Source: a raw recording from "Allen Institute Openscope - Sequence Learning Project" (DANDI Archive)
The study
Head-fixed mice on a running wheel passively watch three 2 s greyscale natural movie clips (A, B, C) while two-photon microscopy images visual cortical areas. Sessions in random order come before and after training with the fixed order A-B-C. The study asks whether neurons come to predict a learned sequence, and whether this is common to several areas.

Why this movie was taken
It is one recording of many, not chosen for what it shows; a random-order session with three earlier training sessions on record. Awake male mouse 684475, 109 days old, Cux2-CreERT2;Camk2a-tTA;Ai93(TITL-GCaMP6f); anteromedial visual cortex, one plane 170 µm deep. GCaMP6f in upper-layer excitatory neurons brightens when a cell fires. Left: fluorescence. Right: dF/F against each pixel's median in this clip, 0% (black) to +36% (white); flickering speckle is noise. 142 frames over 59.25 s, about 0.42 s apart, each averaging 4 raw frames, so brief events are blurred; smoothed; 1.21 µm per pixel. Starts 4 min into the session. Stimulus onsets (s): grey 0.8, 10.8, 24.8, 26.8, 38.8, 46.8; A 16.8, 30.8, 32.8, 50.8, 52.8, 58.8; C 6.8, 12.8, 18.8, 20.8, 42.8, 44.8, 48.8, 54.8, 56.8; B at the other 2 s steps (from -1.2). Mean running speed is 0 throughout.

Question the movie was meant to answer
Which cells, if any, change in brightness, when, and does this relate to the clip or grey screen shown?

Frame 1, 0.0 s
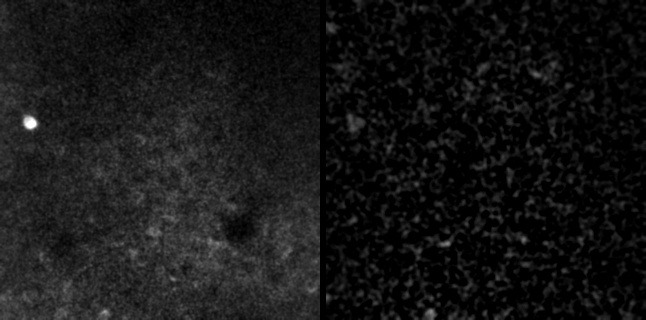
The tissue is layer 2/3 of anteromedial visual cortex, a higher visual area, where excitatory neurons combine input from primary visual cortex with local and feedback signals. When one of these cells fires, calcium enters through voltage-gated channels and GCaMP6f brightens within tens to hundreds of milliseconds. After brief firing it fades fast (half-decay about 0.14 s in visual cortex of Thy1-GCaMP6f mice, PMC4177405), and more slowly after sustained bursts. Upper-layer firing is usually sparse, so most cells should be silent at any moment. The experiment asks whether particular neurons follow clips A, B, C or grey, in a mouse already exposed to the A-B-C sequence and now seeing random order.

At this moment, late in a B clip and with the mouse still, the population is mostly quiet. Labelled dendrites and axons give a dim, uneven haze, with only a few faint cell bodies standing out; the dark gaps are probably blood vessels that lack the indicator. One soma at the lateral edge of the haze is far brighter than the rest but only slightly above its own median, so its brightness is mostly a standing feature, perhaps heavy indicator expression or high resting calcium. A small cell at the bottom edge is modestly raised and may have fired recently. A single frame cannot tie either to clip B.

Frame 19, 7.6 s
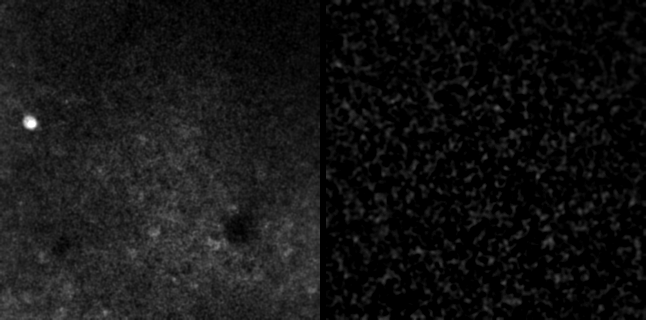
The neuron at the bottom edge fires a strong burst just after clip B gives way to grey (0.8 s). Its small signal at 0.0 s has decayed to baseline by 0.8 s; by 1.3 s, 0.5 s into grey, its soma has doubled in brightness and several dendrites light up for tens of micrometres. Back-propagating action potentials probably opened voltage-gated calcium channels along them, though synaptic input or local dendritic spikes could add to this. The dendrites are almost dark again by 1.7 s while the soma keeps more than half its signal, as expected for thin processes that clear calcium faster; by 3.8 s the soma too is near baseline. The timing suits a response to the end of B or to grey onset, but a single spontaneous burst would look the same.

A compact spot farther up, perhaps a small soma or process, brightens at 0.8 and 1.3 s. Another cell is a first candidate for late B: it rises at 4.2 s, peaks at 4.6 s as the first of two B clips ends, fades after 5.0 s, and rises weakly again at 6.3 and 6.7 s as the second ends. Early in C, at 7.6 s, no cell is clearly active, and the bright lateral soma has stayed nearly constant, supporting a standing signal.

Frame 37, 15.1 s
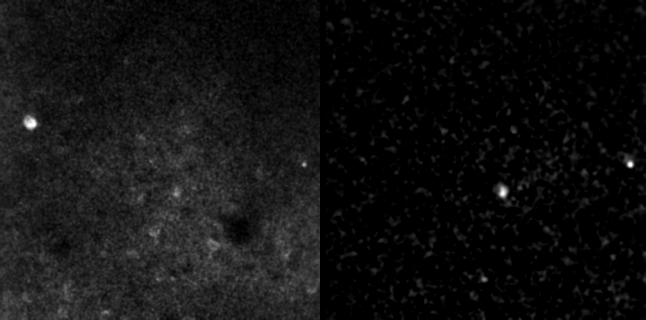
Single neurons fire in brief, separate bouts against a quiet population. One central cell is the first hint of stimulus-locked firing: it is silent early in C, bright at 8.8 s as C ends, and back to baseline by 9.2 s. In the next C it stays quiet until 14.3 s, peaks at 14.7 s, 0.1 s before the clip ends, and is already fading at 15.1 s. A peak before B appears favours late C content over B onset or the transition, although the averaged frame may overlap the switch. Two matches could still be chance.

A soma beside the vessel fires at 13.4 s, 0.6 s into C, its ring shape marking a nucleus that excludes GCaMP6f, and is nearly quiet by 14.3 s. It showed nothing in the previous C, so its response is unreliable or unrelated. A lateral-edge cell fires at 9.2 s, 0.4 s into B. Two other bodies flash at 13.0 s, when the tissue texture matches the rest of the recording least, so a slight focal shift may explain them.

A tiny spot near the far edge, perhaps a dendrite in cross-section, brightens at 11.3 s in grey and at 15.1 s early in B, arguing against simple clip selectivity.

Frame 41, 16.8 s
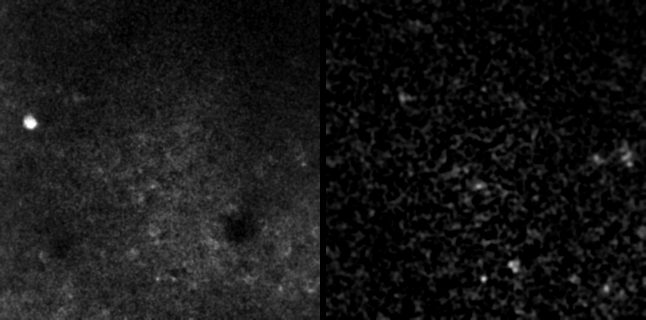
The central cell's firing was brief: its signal is gone by 15.5 s although B continues. That fits a response to late C better than one sustained through B, though spontaneous firing remains possible.

The tiny far-edge structure instead peaks in mid-B, about 60% above baseline at 15.5 and 16.0 s, and is nearly back to baseline by 16.8 s. A diffuse, roughly soma-sized glow beside it rises with it and outlasts it, so the spot may be a process of a neuron lying mostly out of focus. It was silent through the middle of every earlier B clip, and its other event, at 11.3 s, fell in grey, so a spontaneous bout of firing is likelier than tuning to B.

At 16.8 s several scattered cells or processes are weakly raised. This is too close to A onset to be a clear visual response to A, and one was already faintly raised at 16.4 s, late in B. The background speckle strengthens because the neuropil is about 1% brighter, which may reflect shared activity in dendrites and axons.

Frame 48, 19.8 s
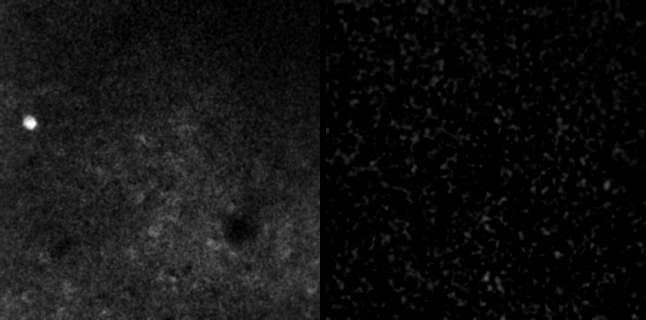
Three widely separated neurons or processes brighten together just after clip A begins, the first sign of a shared response to A. A soma-like body near the bright lateral cell and a compact central spot are already faintly raised at 16.8 s; at 17.2 s, 0.4 s after onset, these two and a body at the opposite edge stand 44-49% above baseline, and by 17.6 s all three are below 10%. That speed suits a short burst: with a GCaMP6f half-decay of about 0.14 s (measured in Thy1-GCaMP6f mice, PMC4177405), some three half-lives pass between frames. The tissue texture elsewhere looks as it usually does, so movement is not needed to explain the event, though a small focal shift cannot be excluded. The neuropil also brightens by about 1%, so wider activity may accompany A onset. One event could still be chance or arousal.

Through the rest of A the population is quiet. At 19.3 s, 0.5 s into C, a ring-shaped soma beside the vessel rises modestly, then fades by 19.8 s. It is probably the cell raised at the same phase of C at 13.4 s, which makes a weak, unreliable early-C response worth following.

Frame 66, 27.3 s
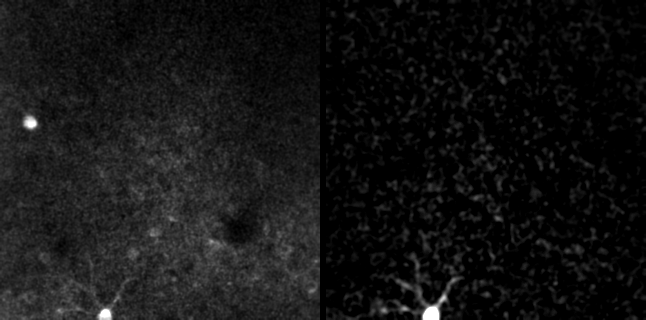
The bottom-edge neuron fires again from the start of grey. It is silent at 24.8 s as B ends, nearly 40% above baseline at 25.2 s, 0.4 s into grey, with its dendrites faintly lit, and close to baseline at 26.5 s. It rises again at 26.9 s as a second grey period begins, and by 27.3 s its soma has doubled in brightness with several dendrites lit. Its first burst also came about 0.5 s after B gave way to grey, so a response to B's offset or grey onset gains support, although grey at 10.8 s evoked none. The second bout came without a change of picture, so grey itself or internal activity must also matter. A small soma near its dendrites brightens at 25.2 s too.

The central cell fires at 20.6 and 21.0 s, around the end of C, and weakly at 22.7-23.1 s around the end of the next, again favouring late C content. The vessel-side cell rises weakly 0.6 s into C (21.4 s), but also in B at 24.0 s. A process beside a faint soma lights up in mid-C (21.4-22.3 s). The soma near the bright lateral cell brightens once early in B (23.1 s), without its two partners. The late-B candidate rises again at 24.4-24.8 s.

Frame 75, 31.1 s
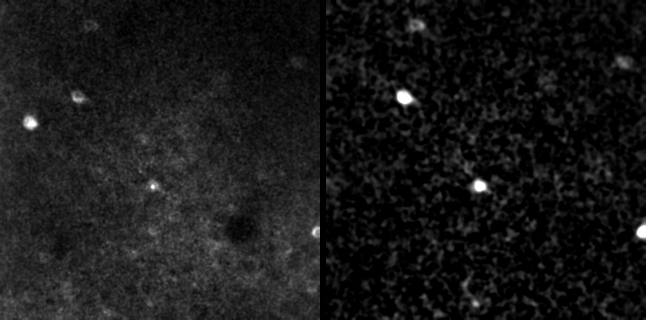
Three widely separated structures brighten together just after clip A begins, now for the second time. At 31.1 s, 0.3 s after onset, a ring-shaped soma near the bright lateral cell, a compact central spot and a body at the opposite edge exceed the dF/F ceiling; all were quiet at 30.7 s. They match the trio at 17.2 s, 0.4 s after the previous A, so an onset-locked response to A is now the stronger reading. Fainter bodies at the upper and lower margins rise with them, as some did at 17.2 s, so the group is probably larger than three, and the neuropil brightens by about 1%. Both A clips followed B, a step outside the trained order; the A-after-A switch at 32.8 s could separate clip from transition.

The bottom-edge neuron keeps firing through grey: its soma stays at about twice its baseline from 27.3 to 28.6 s, although its dendrites are nearly dark by 28.2 s, then fades to near baseline by 29.8 s. Faster calcium clearance in thin processes cannot alone explain so long a gap; perhaps only the first, densest spikes raised dendritic calcium. Two lateral-edge cells brighten early in B (29.4-29.8 s), and the late-B candidate rises again before B ends.

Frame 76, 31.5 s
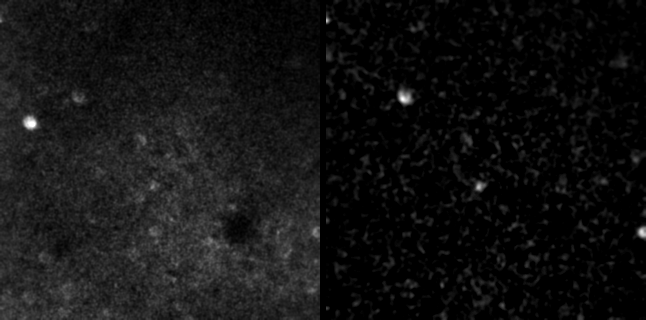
The three cells that brightened together at the onset of A have largely stopped firing, and their calcium is now being cleared although A continues. All three stay above baseline 0.7 s into the clip: the soma near the bright lateral cell and the body at the opposite edge keep about two-fifths of their peak, the central spot a third. This fading fits a short burst followed by extrusion and buffering of calcium and GCaMP6f decay, and so supports a transient response to A onset over one sustained by its content. The residue is larger than at 17.6 s, so firing probably went on a little longer or started later this time.

The fainter bodies that rose with the trio fade in the same way, as members of one group would. The rest of the tissue keeps its texture, and the neuropil drops back to its usual level, so nothing here requires the focal plane to have moved.

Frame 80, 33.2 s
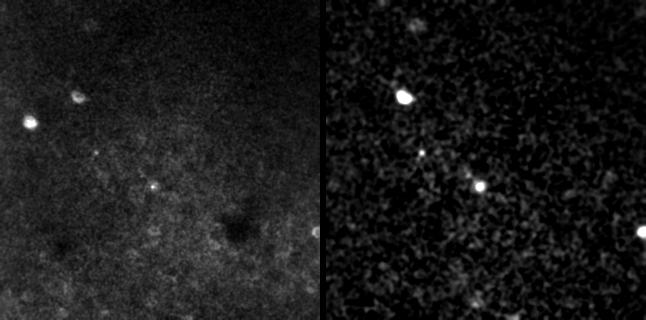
The same three structures respond again when clip A restarts, so arriving from B is not required. The soma near the bright lateral cell, the central spot and the body at the opposite edge are nearly at baseline by 31.9 s and stay quiet through the rest of A. All three then exceed the dF/F ceiling at 33.2 s, 0.4 s after onset. Three matches in three A onsets make chance unlikely and favour early A content, or the abrupt restart of the clip, over a B-to-A transition or sustained A content.

What drives them together is less certain. Shared visual input is the simplest cause; an arousal or body response to A could add to it even without running. At 33.2 s another tiny spot joins, and the neuropil is about 2% above its usual level, so dendrites and axons around these cells are probably active too. Tissue texture is unchanged, which speaks against a focal shift as the main cause.

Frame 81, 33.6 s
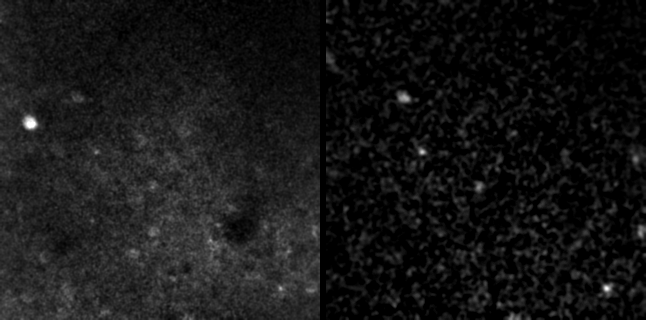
The three A-onset structures are already losing their signal 0.8 s into the clip, repeating the brief response of the previous A. The soma near the bright lateral cell, the central spot and the opposite-edge body all remain above baseline at 33.6 s but keep only about a quarter of their peak. This fits firing confined to early A, followed by calcium clearance; losing about three quarters of the signal in 0.4 s is well within the speed of GCaMP6f after a short burst. The neuropil is still about 1% raised, so activity around the cells outlasts their own peak.

Not everything falls in step. The tiny spot that joined at 33.2 s, probably a dendrite or other process, dims much less, and another small structure toward the far lower edge brightens only now. Different timing suggests these are separate neurons or compartments with their own firing. The new spot's single appearance does not establish a response to A.

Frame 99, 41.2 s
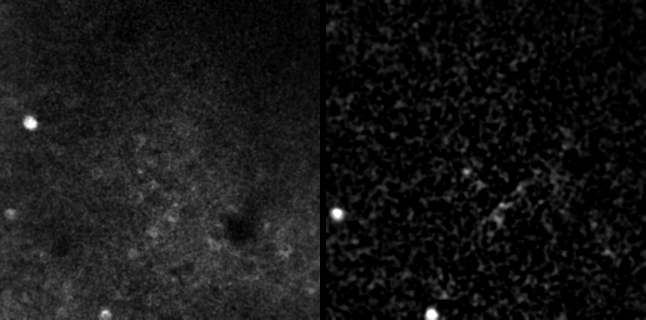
The bottom-edge neuron fires its third burst, again at the start of grey. It is silent at 38.7 s, just before grey, and at 39.1 s, 0.3 s after onset, its soma is far above the dF/F ceiling with dendrites lit; the dendrites dim by 39.9 s, while the soma stays bright through grey and is fading at 41.2 s as B plays. Grey following B is now a stronger candidate than spontaneous firing, but no burst came in the grey at 10.8 s, so the response is unreliable.

A lateral-edge cell becomes a candidate for late A and early B. It is already bright at 34.5 s, late in A, stays so at 34.9 s as B starts, and fires again at 37.4 and 41.2 s, within 0.6 s of the next two B onsets, with baseline between. It also brightened early in B at 9.2 and 29.4 s, so early B is the more regular trigger.

The late-B candidate rises again at 36.6-37.0 s. A central ring-shaped soma fires during grey (39.9-40.8 s) and fades by 41.2 s, when a faint oblique streak beside it may be its dendrite. The A-onset trio is quiet at 34.9 s, but its soma rises weakly at 37.4 s, so it may not be strictly A-selective.

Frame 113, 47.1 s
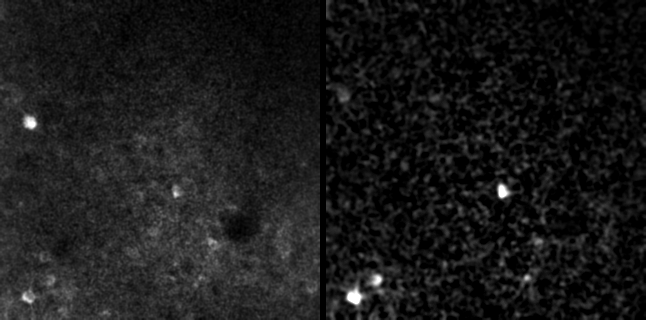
The central cell now gives the strongest evidence for clip-locked firing: it fires around the end of both C clips. It is quiet through 44.1 s, rises at 44.5 s, 0.3 s before C ends, peaks at 45.0 s as C repeats, and is back near baseline by 46.2 s. It is fully bright again at 46.6 s, 0.2 s before C gives way to grey, and stays so at 47.1 s. It is the same cell that signalled at 8.8, 14.7 and 20.6 s, so it fires at C's end whether B, C or grey follows, and usually begins before the clip is over. That favours late C content over a response to C's offset. A tiny spot nearby, perhaps a process, brightens with it at 44.5 and 46.6 s.

Two neighbouring somata in the lower lateral corner brighten at 47.1 s, 0.3 s into grey, but were silent at 45.0 s, so C's end alone does not drive them. One of them had also brightened just after grey onset at 25.2 and 39.1 s. The process that lit up in mid-C at 21.4-22.3 s does so again at 45.8-46.2 s.

The lateral-edge cell's signal has almost gone by 42.0 s although B continues, consistent with a brief early-B response.

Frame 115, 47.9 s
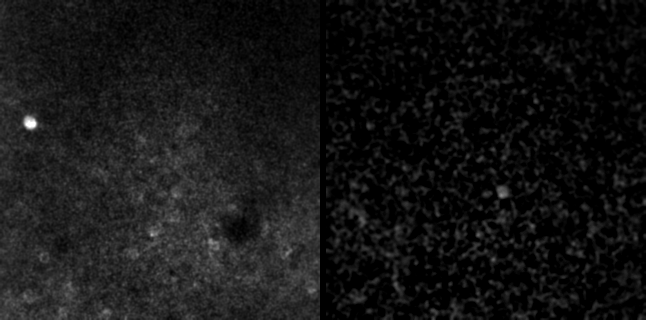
The cells that lit up around the switch to grey fall silent, so grey does not sustain their firing. The two neighbouring somata in the lower lateral corner dim together, still raised at 47.5 s and near baseline by 47.9 s. This fits one short bout of firing followed by calcium clearance and GCaMP6f decay.

The central cell, which began to fire before C ended, loses most of its signal between 47.1 and 47.5 s, from about 50% to little more than 10% above baseline, and holds that faint remnant at 47.9 s, 1.1 s into grey. The change between the last two frames lies within the noise, so it shows no real recovery; a few late spikes could keep calcium slightly raised. The sharp fall is the usual speed of GCaMP6f after a short burst. The neuropil, brightest just after the switch, settles back as well, so a brief rise in surrounding activity accompanies the end of C and the start of grey.

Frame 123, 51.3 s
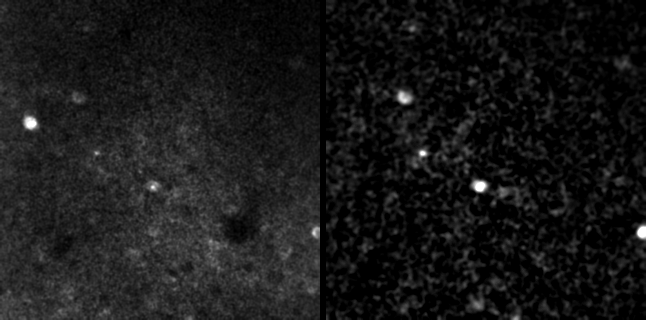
Three earlier candidates fire again in contexts that test their tuning. The bottom-edge neuron gives its fourth burst, with lit dendrites, at 48.3 s, 1.5 s into grey. Its soma is still raised early in C at 49.2 s and near baseline by 49.6 s. This grey followed C, so grey after B is not required, although all the fast bursts, within about 0.5 s of grey onset, did follow B. The central ring-shaped soma that fired in the previous grey fires with it at 48.3-48.7 s, so more than one cell is active in grey.

The vessel-side soma fires at 49.6 s, 0.8 s into C, much as at 13.4 s, which strengthens a weak early-C preference.

The central cell, quiet at 49.6 s, is already rising at 50.4 s, 0.4 s before C ends, and peaks at 50.8 s. A rise that early cannot be a response to C's offset, so late C content gains support. A tiny spot nearby follows the same course.

At 51.3 s, 0.5 s into A, the trio brightens for the fourth time in four A onsets, now after C, so the preceding clip matters little. Its members were faintly raised at 50.8 s but not at 50.4 s, much as at 16.8 s when A followed B, so frame averaging across the onset explains this best.

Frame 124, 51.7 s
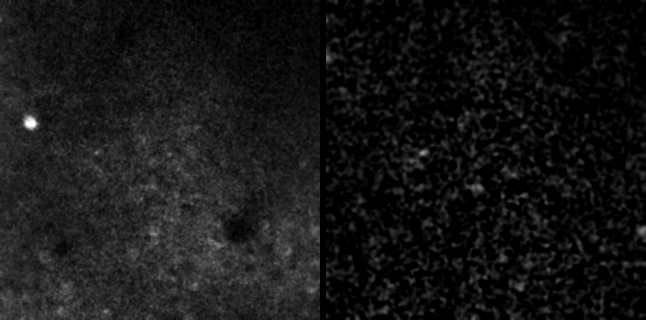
The A-onset cells lose most of their signal within 0.4 s while clip A continues, the same brief course as after earlier A onsets. By 51.7 s, 0.9 s into the clip, the central spot and the opposite-edge body fall from above the dF/F ceiling to faint remnants, and the soma near the bright lateral cell, which had responded least this time, is lost in the noise. No new cell clearly takes over, so the imaged cells show no sustained response to A here.

A short burst followed by calcium clearance explains this: a GCaMP6f half-decay of about 0.14 s, as in other visual-cortex recordings (PMC4177405), leaves little after one frame interval. The neuropil stays about 1% raised, so surrounding dendrites and axons remain active longer. A dark vessel profile in the lower lateral area looks smaller than at 51.3 s, so a slight focal shift cannot be excluded, but the tissue texture is otherwise unchanged. The tiny spot between the soma and the central spot, probably the process that joined at 33.2 s, again fades least.

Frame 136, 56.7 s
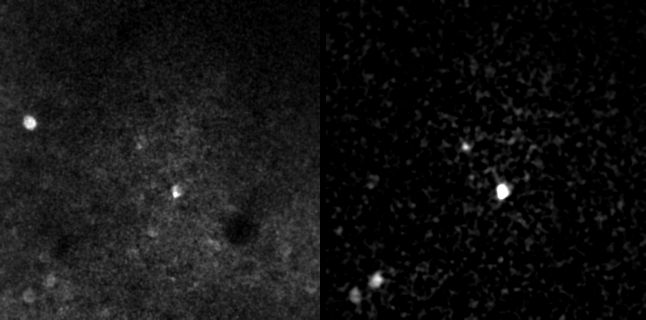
Two functional groups take turns, one at early A and the other at late C. The A-onset trio is quiet at 52.5 s, late in the first A, already raised at 52.9 s as A restarts, joined by its companion tiny spot at 53.4 s, and gone by 53.8 s. That makes five responses in five A onsets, each brief, although this one is among the weaker. The tissue texture does not change with it, so brief firing to early A content remains the best reading.

The central cell is silent from 55.0 to 56.3 s in C, then far exceeds the dF/F ceiling at 56.7 s, just before C ends, which favours late C content over a response to offset. The tiny spot nearby, which also rose at the ends of the last three C clips, rises with it, so late C probably drives more than one structure. The two lower lateral somata join weakly; both were silent at most earlier C endings, so they are less reliable.

The lateral-edge cell brightens late in A at 54.6 s and is still raised at 55.0 s as C begins. It did the same late in A at 34.5 s when B followed, so late A content, rather than B alone, can drive it.

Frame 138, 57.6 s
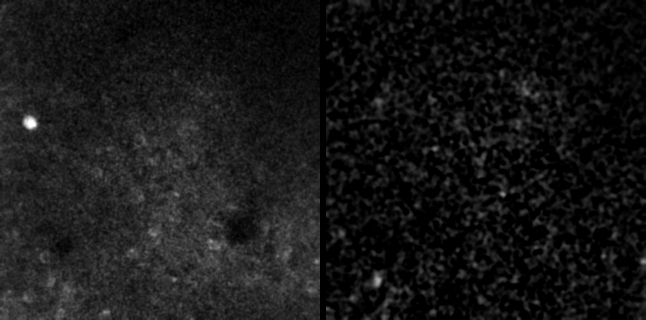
The late-C cells stop firing as clip C restarts, and their calcium signals fade. The central cell is still above the dF/F ceiling at 57.1 s, 0.3 s into the repeat, but over a smaller area, and only a pinpoint remains at 57.6 s. This fits a burst that ended near the clip boundary, followed by calcium clearance and GCaMP6f decay, and argues against tuning sustained through C. Its loss of about four fifths in 0.4 s matches its fall after earlier C endings.

The companion spot has nearly gone by 57.1 s, as a thin process or a weaker event might. The two lower lateral somata fade more gradually, and one is still raised at 57.6 s, so the cells do not share one time course.

A small lateral-edge structure brightens at 57.1 s, 0.3 s into C, and is gone by 57.6 s. It also brightened soon after C began at 13.0-13.4 and 49.2 s, though not in every C, so it is a candidate for an unreliable early-C response.

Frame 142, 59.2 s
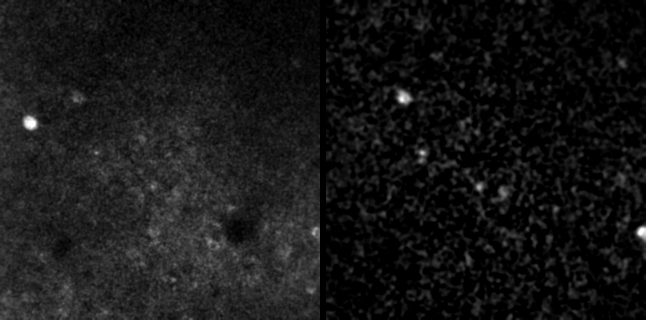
The late-C cell hands over to the A-onset group within one frame as C gives way to A, the clearest clip-related pattern in this recording. The central cell is barely raised at 58.4 s, far exceeds the dF/F ceiling at 58.8 s, right as C ends, and is faint by 59.2 s. It has now signalled near all nine C endings, though weakly at 22.7 s, whatever came next, favouring late C content; the lower lateral somata stay quiet, so they are less reliable.

By 59.2 s, 0.4 s into A, the trio and companion spot are raised, their sixth response in six A onsets, with tissue texture unchanged. The central cell's fall from 66% to 14% above baseline is as fast as after its other bursts, so it needs no focal shift. The trio's soma and central spot were faintly raised at 58.8 s but not at 58.4 s. The same small rise came at 16.8 s when A followed B, so overlap of the averaged frame with the onset explains it better than anticipation after C.

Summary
Layer 2/3 excitatory neurons in this higher visual area combine visual, local and feedback input and fire sparsely; each burst lets in calcium, which GCaMP6f reports and the cell then clears. The population stayed mostly quiet, with brief bouts in a few cells at set phases of a clip, like the sparse, episodic movie responses of primary visual cortex (PMC8397750). A ring-shaped soma near the bright lateral cell, a central spot and a body at the opposite edge rose together just after all six A onsets (17.2, 31.1, 33.2, 51.3, 52.9-53.4, 59.2 s), with little signal left within about a second. A neighbouring central cell signalled near all nine C endings, often starting before the clip was over (46.6, 50.4, 56.7 s) and weakly only at 22.7 s. A lateral-edge cell fired early in most B clips and late in some A clips; another cell fired late in six of ten B clips (peaks 4.6, 6.7, 24.8, 30.7, 37.0 s, faint at 0.4 s). A bottom-edge neuron burst in four of five grey periods, from 1.3, 25.2, 39.1 and 48.3 s. The tissue texture around the cells stayed as usual during the A and late-C events, so focal shifts are at most a minor contribution.

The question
The movie answers this largely with yes for a few cells. The A-onset group and the late-C cell are the most consistent: each responded to every repeat of its clip, whatever came before or after. Their fast fading is normal for GCaMP6f (half-decay about 0.14 s in visual cortex of Thy1-GCaMP6f mice, PMC4177405). In recordings of the same field on the two previous days, the A group again brightened around A onsets and the central cell around C endings. The bottom-edge neuron's link to grey is real but variable in delay, and one grey period evoked nothing; the day before it again fired mostly late in grey, and it was silent in a training clip without grey. Early-C firing beside the vessel occurred in four of nine C clips. The faint rise of the A group right at A onset occurred after B (16.8 s) as well as after C, so frame averaging explains it and anticipation is not supported. Repeats are few and clip-locked arousal is not excluded. One random-order session cannot show learned prediction.

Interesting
1. The lateral-edge cell, which prefers early B, also fired late in A (34.5, 54.6 s, weakly at 32.4 s), including when C followed. If training taught that B follows A, this could be anticipation of B, but similar content in late A and early B is at least as likely. Confidence is low. Comparing this cell's late-A response before and after training, over many repeats and without frame averaging, would test it.

2. The bottom-edge neuron's dendrites lit at the start of bursts and were nearly dark by 28.2 s, while its soma stayed at about twice its baseline until 28.6 s. Faster clearance in thin processes cannot alone explain this if firing continued; perhaps only the densest early spikes, or local dendritic spikes, raise dendritic calcium. I am confident of the timing, less of the mechanism, and the soma's brightest part may be clipped. Faster soma-dendrite imaging, ideally with voltage recording, could separate these.

3. The lateral soma stayed very bright, compact and filled, with little dF/F change. Heavy expression, indicator in the nucleus or poor health could explain this. It was equally bright in the two previous days' recordings, so it is a stable feature of this cell; the cause is uncertain. A z-stack and a nuclear marker would help.

